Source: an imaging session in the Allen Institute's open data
# The background sways the pace: visual cortex in a mouse that ran with the dots

Nobody asked this mouse to do anything. It stood head-fixed on a disc, with no task and no reward, while moving dots came and went on a screen. It ran for 95% of the 69-minute session and covered about 950 metres, and the dots swayed its pace. When a wide field of them streamed toward its nose, it gained 10 cm/s within a second. When they streamed the other way, it gained nothing. The direction of a small patch of dots in the middle of the screen made no difference.

Many cells in its visual cortex also reported the direction of the wide field. Two small groups cared about the patch, in different ways. One group fired when the patch was alone in the dark and fell almost silent when other dots surrounded it. The other, commonest in a different area, compared the patch's direction with that of the background.

## The system and the experiment

Motion across the whole retina usually means that the animal is moving. Motion confined to one spot usually means that something else is. A visual system needs the first to control locomotion and the second to find objects, and it must extract both from the same image.

In the mouse, primary visual cortex (V1) feeds a ring of smaller visual areas. This session sampled V1 and three of them together: the lateromedial (LM), posteromedial (PM) and rostrolateral (RL) areas. The animal was a four-month-old male whose excitatory neurons made the calcium indicator GCaMP6f. Each area was imaged about 9.5 times a second at two depths, near 170 and 265 micrometres, roughly upper and lower layer 2/3. This yielded 697 cells: 229 in V1, 136 in LM, 132 in PM and 200 in RL. "Activity" below means firing inferred from calcium signals. The eye was filmed too, but its record was noisy and had to be shifted by about a second, so allowances for pupil and gaze are approximate.

After receptive-field mapping, drifting gratings and blank screens, the mouse saw 2,024 one-second displays of dots on a dark screen, half a second apart. A display was a central patch alone, a uniform field, or a patch moving one way on a background moving another. The patch was about an eighth as wide as the field. Either 60% or 100% of the dots moved together, a fraction called coherence, and a few trials had no common direction. "Forward" means toward the nose, assuming the usual placement of the screen beside the right eye.

One accident of geometry matters. Receptive fields in LM and PM were scattered around the patch, but those in V1 were centred about 24 degrees to one side. These V1 cells mostly saw background, so they are no fair test of how V1 treats an object.

## 1. Running follows the background's direction and not the patch's

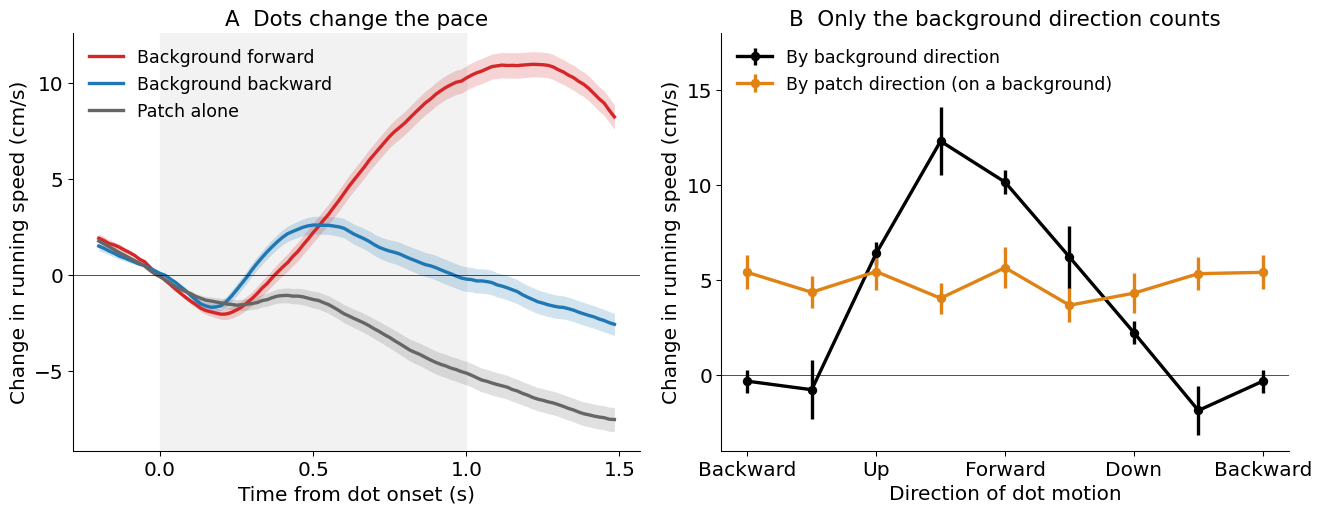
About a second after onset, forward background motion had raised running speed by 10.1 cm/s, against a typical speed of 20 cm/s. Backward motion changed it by −0.3 cm/s. Each average covers 352 trials and has a standard error of 0.6 cm/s. Upward motion gave 6.4 cm/s and downward motion 2.2, so the most effective direction was forward and slightly up.

Two influences were at work. A field with no common direction already added about 6 cm/s, a general boost that began near 0.3 s and ebbed once the field vanished. That ebb probably explains the 5 cm/s lost on lone-patch trials: the mouse slowed by 7 cm/s when the patch followed a full screen, and not at all when it followed another lone patch.

Direction then swung speed by ±4.0 cm/s at 60% coherence and ±7.8 cm/s at 100%. Forward motion gave about 10 cm/s at either coherence, while backward motion went from +2.5 to −3.2 cm/s as the dots became cleaner. Backward motion briefly led, by under 2 cm/s, and forward motion pulled clearly ahead from 0.6 s. The directional effect did not fade in the second half of the dot sequence.

The patch had no detectable vote, as simple averaging over the screen would predict for something covering 1–2% of the field. A forward background with a backward patch still gave 12.7 cm/s, and the reverse arrangement gave −0.8. Control was loose, however: background direction explained 12% of the trial-to-trial variance in speed change. Gratings had no detectable directional effect, though only 47 were shown during running.

Mice on a floating ball are known to turn reflexively when dot fields move (Kirkels and colleagues, 2018). The response here is probably a relative of that stabilising reflex. A world sliding forward is what an animal sees when it slips backward, and running faster would cancel the slip. With a screen on one side and a disc that reports only speed, it could also be an attempted turn.

## 2. Three areas signal the background's direction before the pace follows

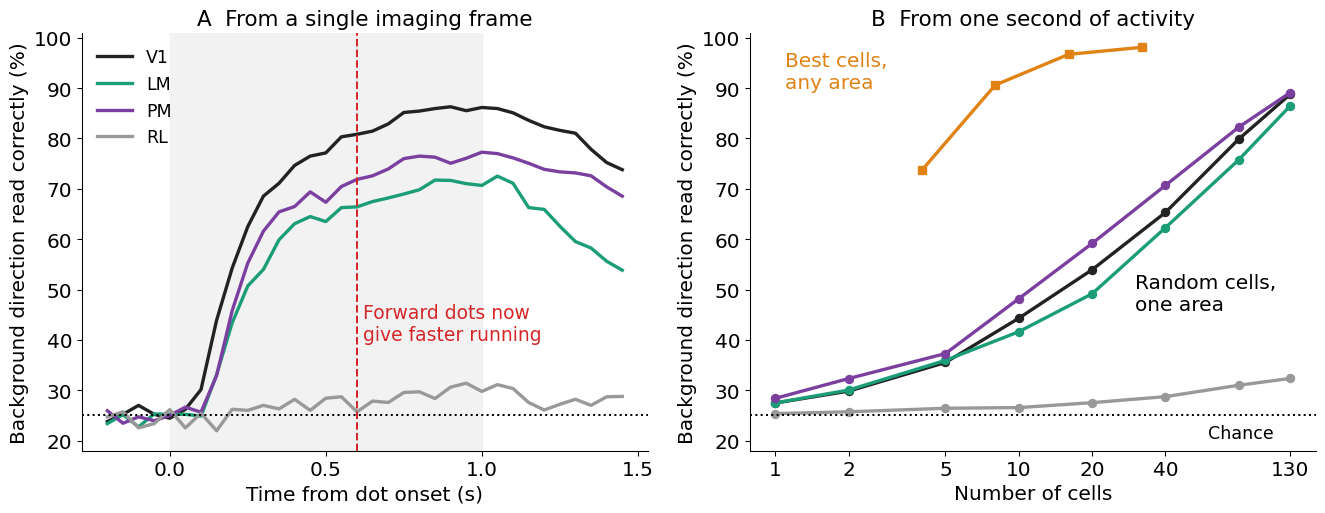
Background direction shaped the activity of 62% of V1 cells, 62% of PM cells and 44% of LM cells, where chance would give 1%. A typical tuned cell gave a little under a third as much activity to the opposite direction as to its favourite. The signal emerged by about 0.15 s and was strong by 0.3 s, well before forward motion produced faster running.

One second of activity identified which of four directions had been shown on 95% of held-out trials in V1, 90% in PM and 88% in LM. This was not an echo of the movement. Running, pupil and eye position together gave only 36%, against 25% by chance, and discounting them left the three areas at 83–91%.

The information was unevenly shared. Twenty randomly chosen cells from one of these areas gave 49–59%, and it took about 130 to approach 90%. The eight best cells in the recording, chosen on separate trials, gave 91%.

Nothing here ties these cells to the reflex. Forward was preferred by 52 of 283 tuned cells, against 74–79 for each other direction, a shortfall small enough to be chance. Among repeats of the same stimulus, a stronger early "forward" signal in cortex did not predict faster running (correlation 0.02 over 704 trials), though so small a sample of cortex could miss a real link. A reasonable guess is that brainstem pathways fed by direction-selective retinal cells adjust the pace, while cortex holds a parallel description. Silencing cortex would test this.

## 3. A group of PM cells fires to the patch only when it is alone

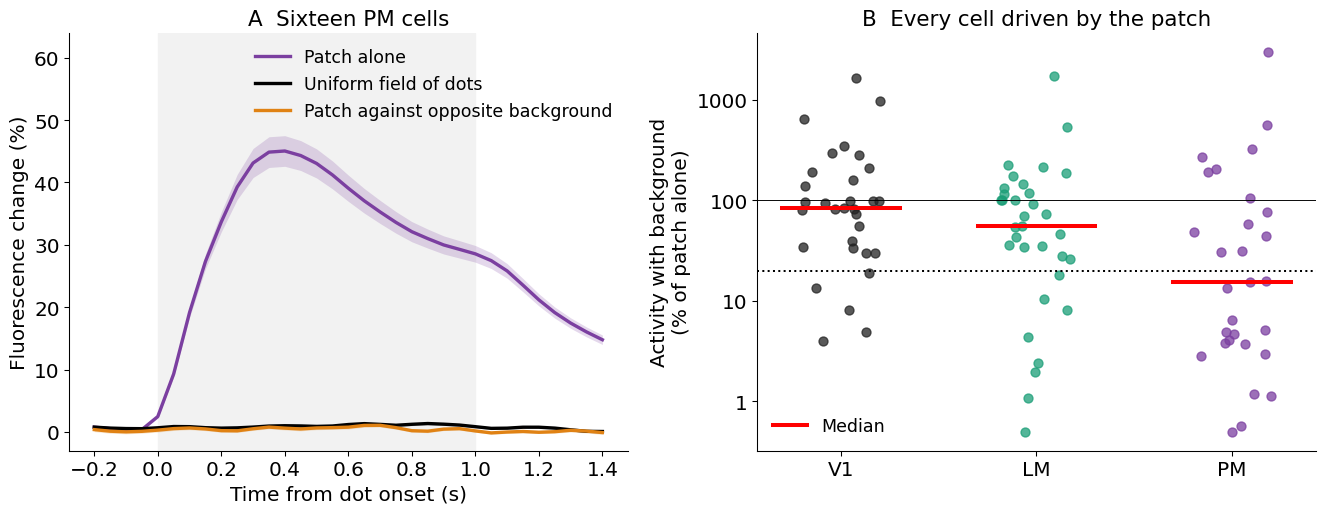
The lone patch drove 29 PM cells. Sixteen of them lost more than 80% of their activity when a background was present. Such near-silencing was less common in LM, where it affected 8 of 33 patch-driven cells, and V1 had a handful of examples despite its offset view. The median patch-driven cell kept 15% of its activity in PM and 56% in LM. The effect does not come from picking lucky cells: PM cells singled out on half of the trials kept just 4% on the other half.

These cells began to respond within about 0.1 s. With a background they showed no opening burst, so at this time resolution the suppression arrived as fast as the excitation. It was also indifferent to direction. A patch moving directly against its background, which ought to stand out most, left the median cell with under 4% of its lone-patch activity. A directionless field suppressed the group about as well. Only 2 of the 16 were detectably tuned to the patch's own direction.

On lone-patch trials the screen was darker and the mouse tended to slow, but neither alone explains the response. Nearly two minutes of black screen left these cells at 5% of their patch activity. They fired fully on the 72 patch trials when the mouse sped up, and stayed at 5% on the 266 background trials when it slowed. Their fluorescence rose several times more than that of the surrounding tissue. They occurred at both depths and behaved alike throughout the dot sequence.

Although only 12% of the PM sample, they supplied 65% of its activity during the patch, over half of that from three cells. PM as a whole was therefore about 1.6 times as active for the small patch as for a screen full of dots. Without them, it preferred the full screen.

Smallness alone was not enough for most of them. The small gratings used for mapping, flashed at the same place, drew from the median cell only 8% of its early response to the lone patch. Only a few cells answered these well while ignoring full-screen gratings, as true size tuning requires. The rest may be sensitive to bright spots in dark surroundings, with motion playing little part.

Such strong suppression is unexpected, because work with gratings has described PM as having unusually weak suppression from the surround (Murgas and colleagues, 2020). The difference may lie in the stimulus, since a background of dots also adds light. In V1, somatostatin interneurons pool excitation from across layer 2/3 and suppress responses to large stimuli (Adesnik and colleagues, 2012). Pooling over all directions would give the indiscriminate veto seen here. Its speed suggests, as a guess, that some of it is inherited from earlier stages.

## 4. Some LM cells compare the patch with its background

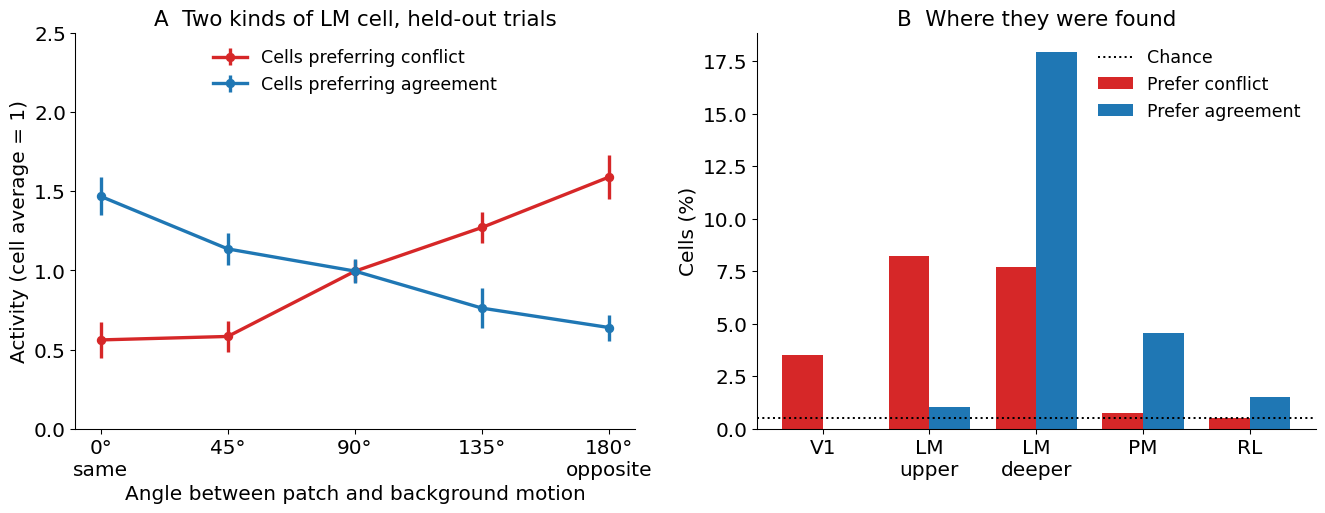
In 19 of 136 LM cells, activity depended on the angle between patch and background motion, beyond the summed effects of the two directions. Chance would give one or two such cells. Eleven preferred conflict and eight preferred agreement. On held-out trials, conflict cells were 2.8 times as active for opposed motion as for uniform motion, and agreement cells were 0.44 times as active. Both changed gradually with angle, and running did not account for LM's overall preference for conflict. The dependence remained without the uniform fields, which lack a patch border, and was more than a product of two separate direction preferences.

Eight of the eleven conflict cells leaned the same way on all four backgrounds. Five barely responded to the patch alone, giving less than a tenth of their response to patch plus background. For them the background was a requirement, the reverse of its role in the PM group.

Conflict cells made up about 8% of LM at both depths. Agreement cells lay mostly deeper, numbering 7 of 39 cells there against 1 of 97 above. With so few cells and one plane per depth, this only hints at a layered arrangement. Nor was the comparison exclusive to LM. V1 had eight conflict cells despite its offset view, and PM had six agreement cells and one conflict cell.

The patch remained a faint signal even in LM. Its direction on a background could be read on 38% of trials (four choices), against 86% for the background on the same trials. V1 and PM each managed about 30%, barely above chance.

Monkey motion area MT is known to contain both cells whose surrounds oppose the centre and cells whose surrounds reinforce it (Born and Tootell, 1992). The ingredients here may be similar: direction-tuned inhibition from the surround for conflict cells, and excitation pooled over space for agreement cells. The first would mark the edge of a moving object, and the second would confirm that the scene moves as one. Inhibition cannot be the whole story, since the conflict cells that need a background must also be excited by it.

## 5. Cleaner motion gives a better signal, and in V1 less activity

Raising coherence from 60% to 100% nearly doubled the directional effect on running, yet it lowered total activity in V1 by 22%. The drop was widespread: 49 V1 cells preferred the noisier dots and 12 the cleaner ones. Totals also fell in LM (19%) and PM (12%), but only because of three very active cells in LM and one in PM. The median PM cell was 13% more active with the cleaner dots. Direction became easier to read, rising from 92% to 98% correct in V1 and from 84% to 96% in PM. Pupil size was the same at both coherences.

The two areas sharpened their signals differently. The typical tuned V1 cell kept its response to its favourite direction and lost about a quarter of its response to the others. The typical tuned PM cell gained about 30% for its favourite and was unchanged for the others. Other work likewise reports mouse cortical cells whose activity rises with coherence in their preferred direction, more so in PM than in V1 (Sit and Goard, 2020). Noisy dots probably give a little drive to V1 cells of every preference, which coherent dots withdraw. Flicker from the noise dots may add to the difference.

Strong activity was rare under either condition. The median cell produced about 0.7 clear calcium transients a minute, counting smoothed peaks above four times the noise. A typical transient raised fluorescence by about 90% and was half a second wide. A full-screen display drew one from 5.6% of V1 cells, 3.7% of PM cells and 2.6% of LM cells, and the most active tenth of cells supplied about half of all activity. Only 16 of the 283 tuned cells gave a clear transient on most trials of their favourite direction. These transients are probably bursts, with single spikes missed. A few dependable cells among many occasional ones would explain why eight chosen cells can match 130 random ones.

## 6. The previous display changes V1's response size, with little memory of direction

When a full screen followed a lone patch rather than another full screen, V1's response in the first half second was 23% larger, and the median cell's 16% larger. The advantage had gone in the second half second. Typical LM and PM cells barely changed. LM's summed response was 16% smaller, but mostly because of one or two very active cells. In PM, a few cells fired strongly in the gap after the lone patch vanished.

The V1 effect looks like recovery from adaptation, since the lone patch left most of these cells unstimulated for two seconds. But the eye contributes a rival explanation. After a lone patch the pupil was about 40% wider, admitting nearly twice the light. Allowing for pupil, gaze and running left a 15% boost, and allowing for pupil alone left only 5%. Recovery in the retina or cortex may contribute, but this session cannot cleanly separate it from the extra light.

Repeating a cell's favourite direction had little effect: −4 ± 6% in V1 and +7 ± 12% in LM. PM showed a drop of 18 ± 6%. However, the following trial, which cannot be a cause, produced an apparent drop half as large, so direction-specific adaptation in PM remains doubtful.

## 7. The RL cells barely see the screen and prefer a slow walk

Only 3 of 200 RL cells had a mappable receptive field, about the chance level, compared with 38–56% in the other areas. Just 6% responded to the full screen of dots, and together the RL cells identified its direction on only 34% of trials.

They did follow locomotion. Their activity peaked at 2–10 cm/s, where it was about 2.5 times that at rest or above 40 cm/s. Once the mouse was moving, 64 RL cells grew quieter with speed and only 3 grew more active. V1 showed the familiar opposite pattern, with 63 cells rising and 11 falling, and its activity roughly halved at rest. LM and PM were mixed. The resting values are uncertain because this mouse so seldom stopped.

The preference for slow speeds survived allowance for stimulus, pupil size and time in the session. It also appeared earlier, during receptive-field mapping. Movement of the tissue is an unlikely cause, since baseline brightness varied by less than 2% across speeds and clear transients showed the same bias (34 cells falling, 7 rising).

Speed was a widely spread signal. With stimulus effects set aside, all 697 cells together tracked it with a correlation of 0.78. A set of 130 cells from any one area gave 0.43–0.67, and ten cells gave almost nothing.

RL is known to combine vision with whisker input (Matsumoto and colleagues, 2025). These cells may follow whisking or stepping during slow locomotion. They may also look at space outside the mapped region, or lie at the border with touch cortex. Their weak visual responses should not be taken as typical of RL.

## What the session suggests

In this one mouse, wide-field motion outweighed a small patch both in behaviour and in the direction signals of three visual areas. The patch was handled by minorities of cells that followed two rules: respond if it is alone in the dark, commonest in PM, and respond according to how it moves against the scene, commonest in LM. Whether that division belongs to the areas or to these particular patches of tissue needs more animals. The session also shows that a passively viewing mouse may be answering the stimulus with its legs, so that activity which seems tuned to visual motion has to be distinguished from activity tuned to the running it provokes.

